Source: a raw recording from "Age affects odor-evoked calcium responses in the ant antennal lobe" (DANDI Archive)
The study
The authors image calcium in the antennal lobe of living clonal raider ants (Ooceraea biroi), about two weeks old (nurse-like) or two months old (forager-like), during general odorants, alarm pheromones or paraffin oil solvent, to ask whether odour coding differs with age.

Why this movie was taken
It is one of many recordings in that comparison, not chosen for what it shows. A 61-day-old worker gets 48% (v/v in paraffin oil) 3-hexanone, a general odorant, triggered from 2.4 to 7.4 s. GCaMP6s, in Orco-positive olfactory sensory neurons, reports calcium in their axons in the glomeruli. Two-photon, right antennal lobe; up is lateral, right anterior, though the picture may be rotated or mirrored. Top row: mean of 4 planes 25-70 µm deep; bottom row: mean of 4 planes 85-130 µm deep. Left: fluorescence, fixed contrast per row. Right: smoothed dF/F against the first 3 volumes (dark grey no change, brighter a rise, black a fall of 25% or more). 40 volumes, 1.21 s apart, 0 to 47.18 s; 0.385 µm per pixel. Planes were aligned in x and y only: depth shifts can cause flicker or lobe-wide mottling, and bleaching slow dimming. Glomeruli outside these planes are missed.

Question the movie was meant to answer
Does fluorescence in the antennal lobe change around the odour, and if so where, when and for how long?

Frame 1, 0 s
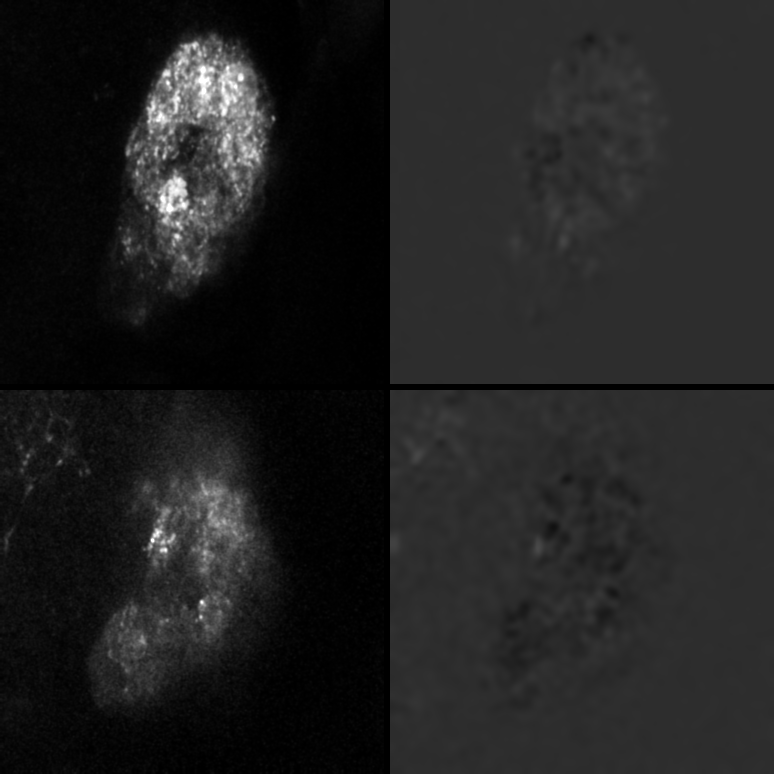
The antennal lobe is the ant's first olfactory relay, and here it is at rest, 2.4 s before the odour trigger. Sensory neurons in the antenna, with odorant receptors paired with the co-receptor Orco, send their axons into this lobe. In insects, axons sharing a receptor generally converge on one glomerulus, where they synapse onto projection neurons and local interneurons. When an odorant opens the receptor channels, spikes travel to the terminals, calcium enters and GCaMP6s brightens, so the signal reports sensory input rather than the lobe's output. 3-Hexanone should recruit only the glomeruli whose receptors bind it, and the experiment asks where and for how long in this old, forager-like worker.

Resting GCaMP6s already outlines the axon terminals: they pack the shallow lobe as dense puncta around a dim core, probably neuropil with few Orco axons, with one brighter cluster beside it. The deeper terminals look dimmer, partly from light scattering, and include a large rounded domain. Brightness here mixes indicator level, axon density and resting calcium, so it does not rank activity. The thin branched processes outside the deep lobe are of uncertain identity. dF/F shows only weak mottling, with no glomerulus-shaped rise; because this volume is part of the baseline, that flatness is partly built in.

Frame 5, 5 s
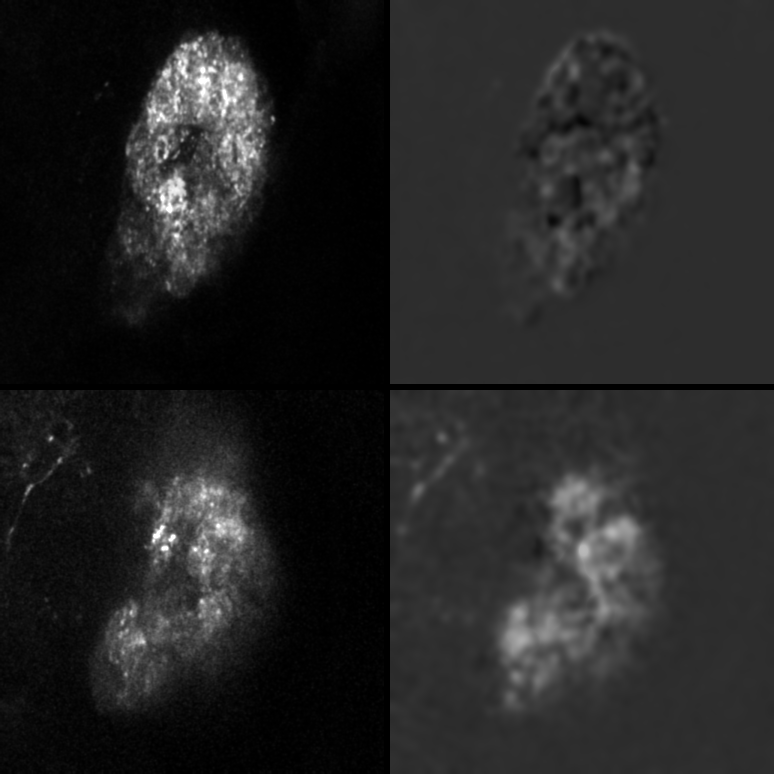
Olfactory sensory neurons are now driving calcium into their terminals across much of the deep antennal lobe, most likely because 3-hexanone has reached the antenna. Deep dF/F is nearly flat up to the trigger, rises faintly in the next volume (3.6 s), then climbs steeply by 4.8 s. That lag probably combines odour travel, slow GCaMP6s kinetics and 1.2 s sampling.

Input is spread over several glomerulus-sized patches: one at one end of the deep lobe, a ring-like one beside it, a connecting strip, and part of the large rounded domain. The ring could mean axons ending mainly in a glomerulus's outer shell, or several active neighbours. At 48%, the odour probably also recruits lower-affinity receptors.

Shallow terminals show only mixed rises and falls that began before the trigger, so depth drift explains them better than odour input. Drift also changes the deep texture and the thin processes, but it would not readily produce such a broad, nearly all-positive rise.

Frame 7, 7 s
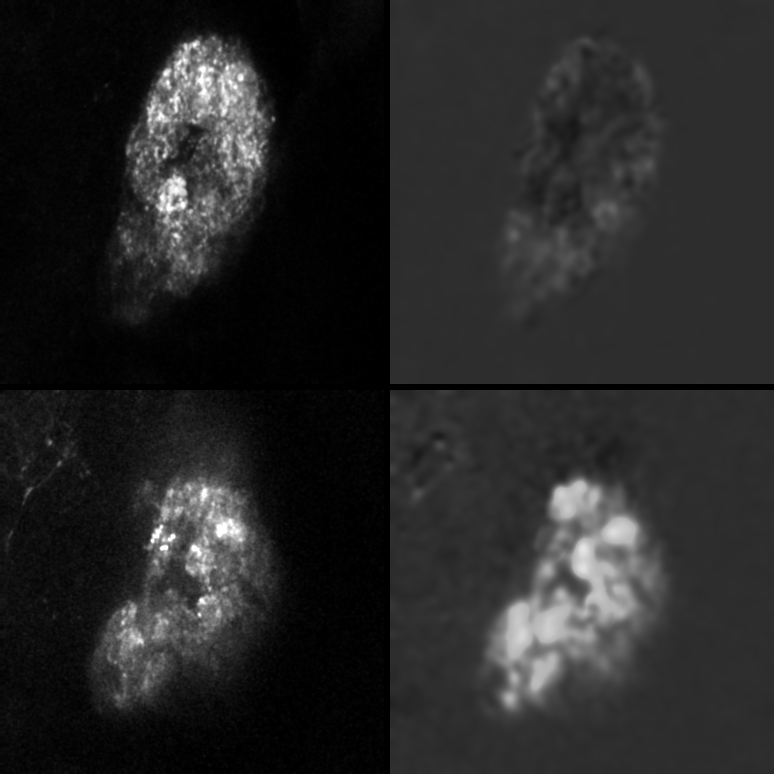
Sensory input to the deep lobe keeps building through the 3-hexanone pulse, and the broad rise resolves into separate glomerulus-sized units. The ring has split into two compact, strongly active patches around a weaker centre, so neighbouring glomeruli now explain it better than axons ending in one glomerulus's shell. In the large rounded domain, two side-by-side patches lead and a third strengthens by 7.3 s, suggesting that the domain holds several glomeruli.

The steepest gain comes by 6 s; afterwards the leading patches change less while weaker ones catch up. Receptors with different affinities could produce this, but GCaMP6s or display saturation could also flatten the strongest signals. Input remains selective: the cluster of bright resting puncta at the deep lobe's edge shows little rise.

Shallow mottling has eased, exposing a faint rise in terminals near the large domain. This may be weak input or out-of-focus deep signal; most shallow terminals show no clear response.

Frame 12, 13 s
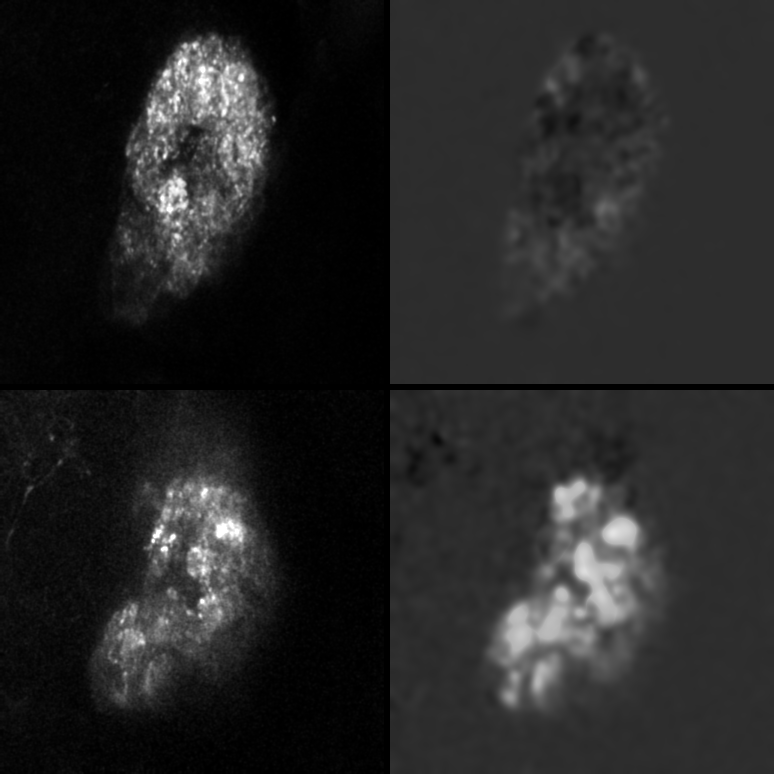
Sensory input to the deep lobe outlasts the odour trigger: 5-6 s after it ended, the same glomerulus-sized patches remain elevated. The rise holds nearly level to about 10 s, then starts an uneven decline. GCaMP6s decays slowly, but probably not slowly enough to explain this alone; 3-hexanone may linger in the air or antennal sensilla, or the neurons may keep firing after the pulse.

The compact patch and the elongated one beside it stay strongest, while the patch at the lobe's end and those in the large domain weaken and separate more clearly by 13 s. Higher-affinity receptors could sustain some inputs as odour falls, though indicator saturation could delay a visible drop.

Shallow terminals flicker with mixed rises and falls at 11 s and largely recover by 13 s, as a brief depth shift would produce. The faint rise near the large domain persists beneath this, but most shallow terminals still show no clear response.

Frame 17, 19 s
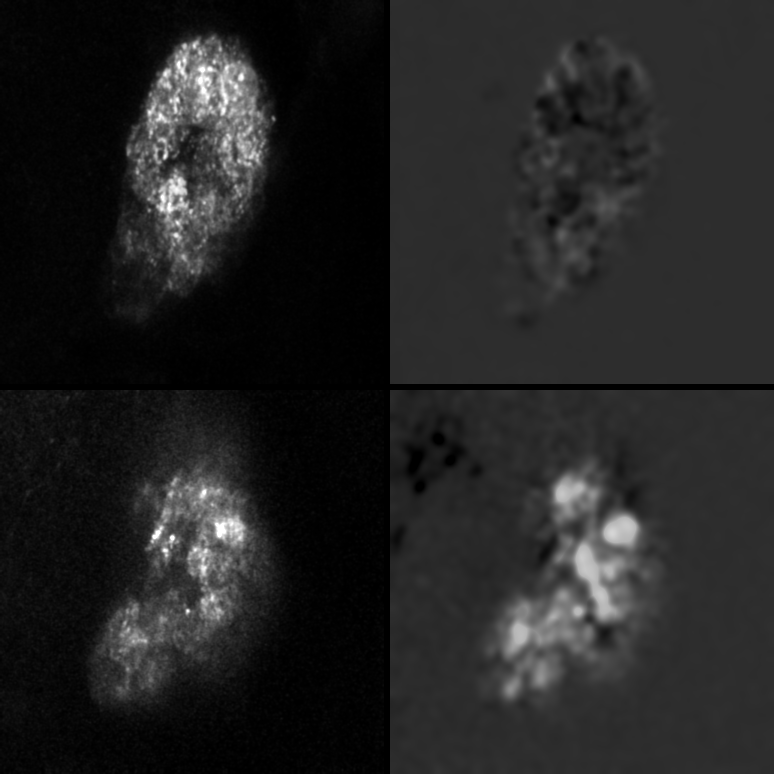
Sensory input to the deep lobe is now receding glomerulus by glomerulus, yet it has not ended almost 12 s after the odour trigger. Terminals in the large rounded domain lose most, fading steadily from a nearly continuous rise into a few weak patches, and the patch at the lobe's end shrinks to a smaller core. The compact patch barely changes, while the elongated one loses its flanks and persists as a narrow strip. This widening difference fits higher-affinity receptors still responding to residual 3-hexanone, although sustained firing or indicator saturation could also hold these inputs up.

Not all of the change need be calcium: the thin processes outside the lobe gradually disappear and the bright resting puncta change shape, so the deep planes are probably drifting in depth. Drift could help narrow the strip and darken spots along its edge, but it explains the selective, progressive decline less well.

Shallow terminals still show only mixed flicker, with no clear late response.

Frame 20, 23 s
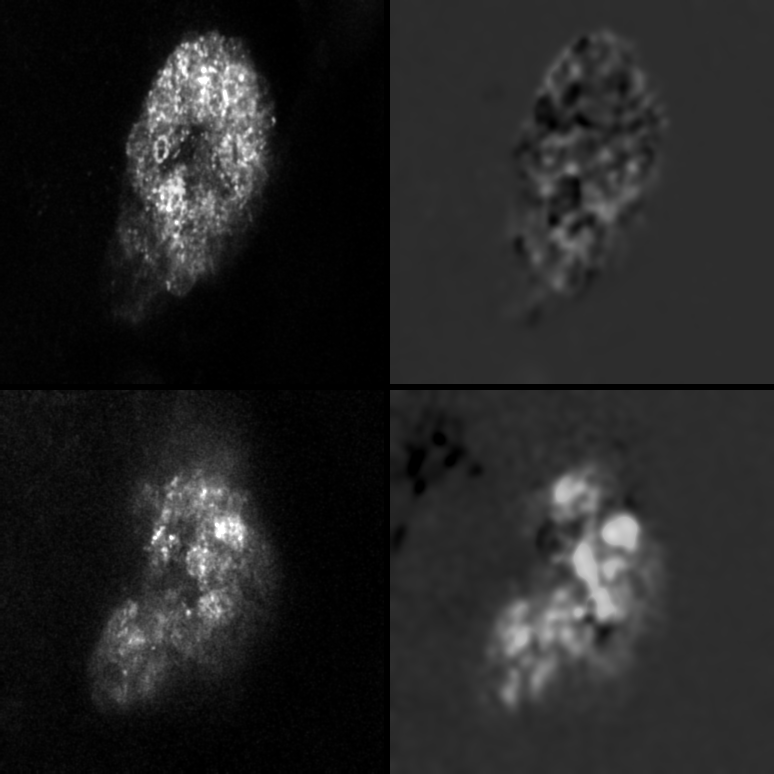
Sensory input to the deep lobe has stopped receding clearly: almost 16 s after the odour trigger, much the same glomerulus-sized patches remain raised. The compact patch and the elongated strip still lead with little change, so their terminals probably still hold high calcium, although saturation could hide a modest fall. Residual 3-hexanone or continued firing remain the likeliest sources, since GCaMP6s decay alone should have lowered the signal more by now.

A small patch flanking the strip strengthens by 22 s and holds at 23 s, while the large domain brightens briefly at 22 s and partly falls back. With no second odour pulse, and with shallow mottling and the bright resting puncta changing over the same volumes, depth movement explains these better than renewed input. Some of the earlier flank loss and domain fading may therefore also have been drift, which weakens the case for affinity-ordered decay.

Shallow terminals still show no sustained response.

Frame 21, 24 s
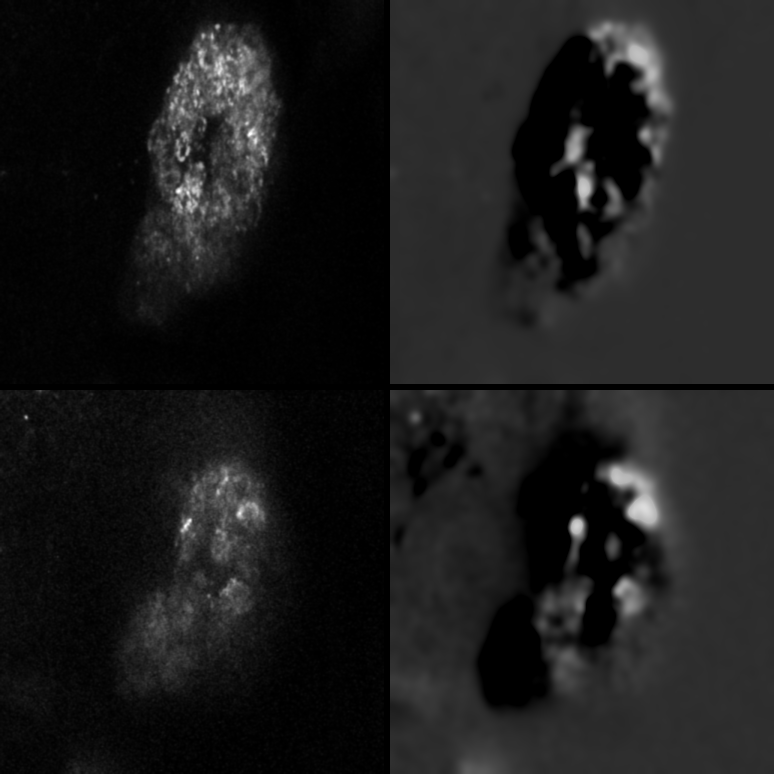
The brain itself has moved within about one volume, so this interval says little about sensory input. The shallow lobe shifts sideways by about 7 µm, carrying its small ring-shaped structure and bright cluster of puncta with it, and the deep lobe moves the same way by about 10 µm. Glomeruli no longer overlie their baseline positions: tissue leaving one side gives false falls, and tissue entering the other gives false rises. The sudden black areas are therefore not widespread inhibition or a calcium collapse, and the bright edge is not new odour input.

Sliding is only part of it. Much of the black area still has lobe beneath it, and the terminals have dimmed at both depths even in their new positions. The compact glomerulus, filled at 23 s, now shows a bright rim, and the large domain looks dim and blurred. This points to tilt or a depth change as well, although calcium could have changed underneath. Muscle contraction or gut movement in the living ant probably caused the shift, but neither is visible. Whether the prolonged odour response continues cannot be judged until the lobe returns.

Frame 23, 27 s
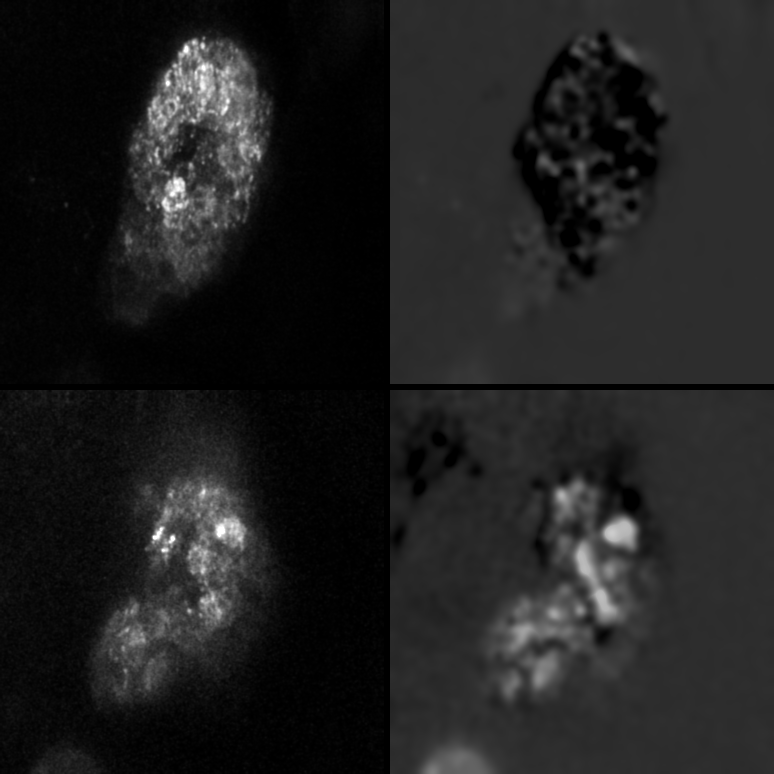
The antennal lobe has slid back close to its baseline position, and sensory terminals in the deep lobe still carry an odour-related rise about 19 s after the trigger ended. At 25 s the lobe was still displaced, by about 13-14 µm; by 27 s the compact glomerulus and elongated strip reappear as the strongest patches. Their return in the same places shows that the false falls came largely from movement, and suggests that calcium stayed raised throughout. The compact glomerulus also looks filled again, so its rim was probably a different optical section.

The rises are all smaller than before the jolt, including those at the lobe's end and in the large domain. Input may have receded meanwhile, but a changed depth could explain much of a loss shared this widely: the thin processes remain missing, and a rounded structure outside the lobe, of unknown identity, has come into view.

Shallow terminals now show widespread speckled falls and are dimmer overall, probably because the planes cut a different set of fine puncta, rather than because of inhibition.

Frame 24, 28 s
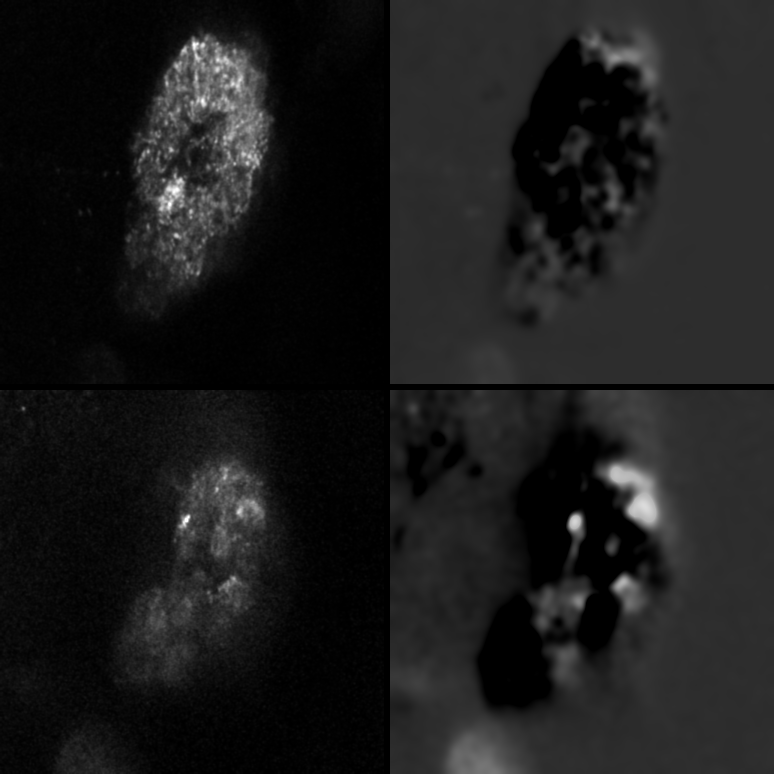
The brain has moved again, so the return at 27 s was brief and sensory input cannot be judged in this volume. The deep terminals slide together by about 11 µm: the compact glomerulus, the bright resting puncta and the rounded structure outside the lobe all shift the same general way. The shallow lobe moves by little more than 1 µm. The tissue may be tilting or shearing as well as sliding, or the jump may have come partway through the volume, after the shallow planes were scanned; repeated body or gut movements could do either.

The apparent responses follow anatomy. The new central spot lies where the resting puncta, which barely responded to odour, have moved, and the strongest edge patch is the displaced compact glomerulus. The large black areas are partly ground vacated by terminals, including one side of the large domain, and partly terminals that have dimmed together, as a new optical section would produce; neither is inhibition.

The compact glomerulus shows its bright rim again, as it did in the first jolt, supporting a changed optical section. It remains the brightest of the deep glomeruli, which is compatible with lingering calcium but does not prove it.

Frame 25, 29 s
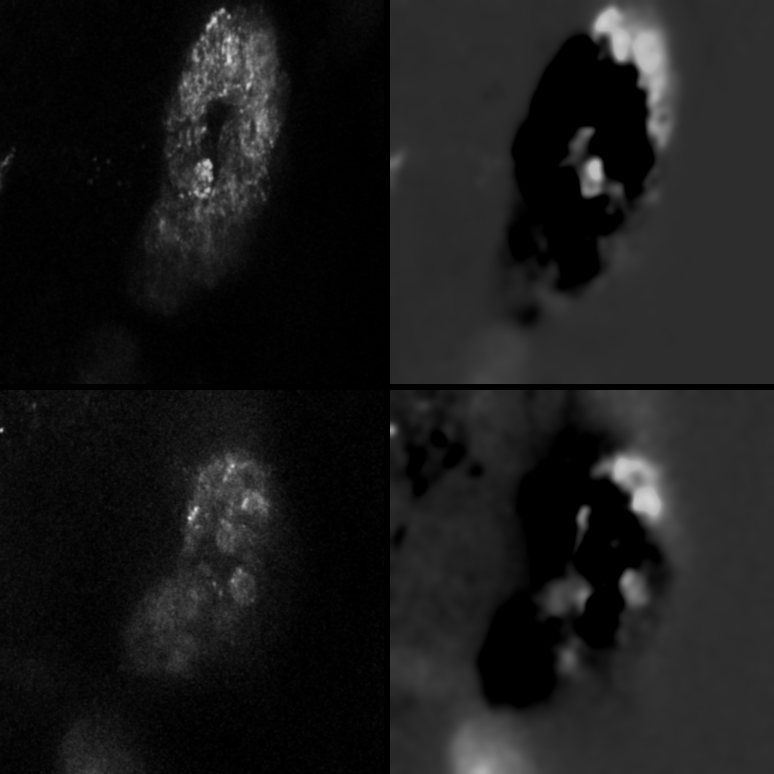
The whole antennal lobe is now displaced, so sensory input still cannot be read. The shallow lobe, which had barely moved at 28 s, slides about 13 µm the way the deep lobe had already gone, while the deep terminals go about 4 µm further. If planes are scanned from shallow to deep, the brain may simply have jumped partway through the previous volume, which would explain that mismatch without tilt or shear.

The apparent shallow responses again follow anatomy: the bright cluster of puncta has moved onto the formerly dim core, giving a false central rise, and terminals entering fresh ground give the bright edge. Depth has changed too. Shallow terminals drop to roughly half their resting brightness even in their new place, the dim core opens into a longer cleft, the cluster becomes a compact rounded group, and several rounded, glomerulus-like units stand out in the deep lobe.

The compact glomerulus stays relatively bright, which is compatible with lingering calcium, but its dF/F compares different tissue and cannot confirm it.

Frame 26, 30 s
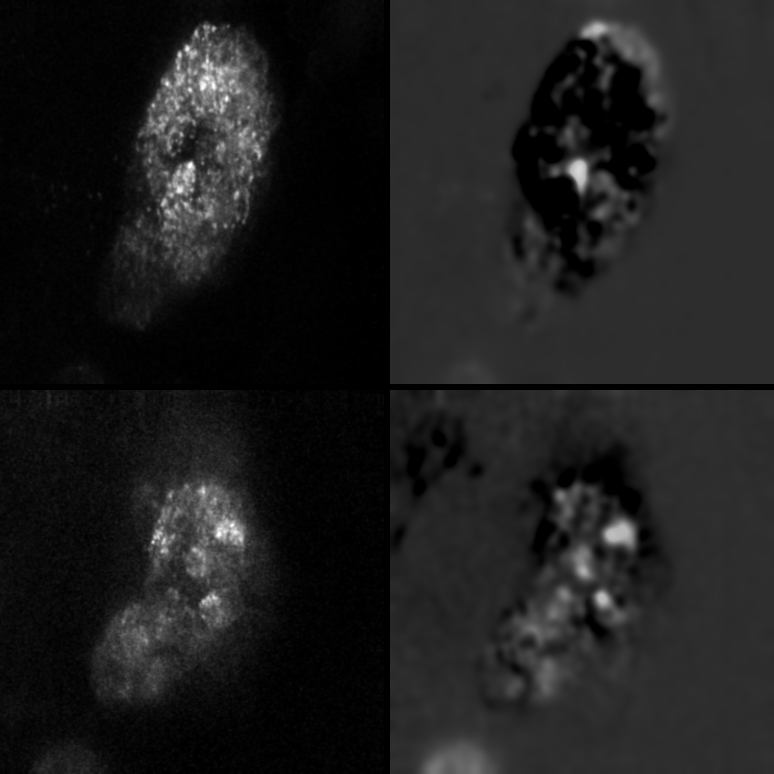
The antennal lobe has slid back toward its baseline position, and the deep sensory terminals again show an odour-compatible rise, about 23 s after the trigger ended. The large false falls over the large domain vanish as its terminals refill that ground. The compact glomerulus looks filled again and is raised at its own site, as it was after the first jolt, so its input probably continued throughout. Its rise is only about half that at 23 s, but the surrounding terminals have dimmed too, so falling calcium cannot be separated from the changed depth.

The other rises are less secure. A central patch coincides with a rounded glomerulus and could be part of the former strip, while the neighbouring rounded unit pairs a bright spot with a dark flank, as residual misalignment would produce. The large domain is only weakly and patchily raised. The thin processes are still missing and the rounded structure outside the lobe remains, so depth has not fully recovered.

Shallow terminals still overlie the wrong tissue: the bright puncta cluster leaves a false rise inside the dim core, amid widespread falls that do not indicate inhibition.

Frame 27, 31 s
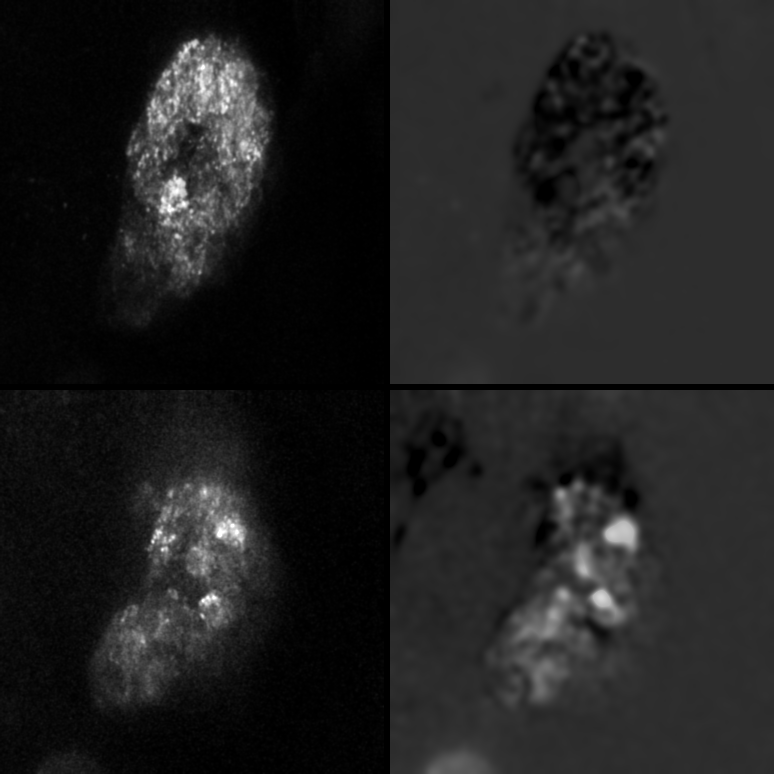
The antennal lobe is back near its baseline position at both depths, and deep sensory terminals still hold an odour-compatible rise about 24 s after the trigger. The compact glomerulus and the bright spot in the neighbouring rounded unit lead together. The spot's rise widens as its dark flank shrinks, so I now give more weight to real calcium there. The large domain also looks more evenly raised. Without a second pulse, better alignment explains this gain more simply than renewed input, and the missing thin processes and persistent outside structure show that depth remains altered.

The shallow lobe returned one volume after the deep lobe, just as it had left one volume later. That supports whole-brain jumps during shallow-to-deep scanning rather than tissue shear.

With the shallow puncta cluster back beside the dim core, its false central rise disappears. Terminals keep mild speckled falls, probably from residual mismatch or bleaching, and a faint rise toward the large domain that may again be weak input or out-of-focus deep signal.

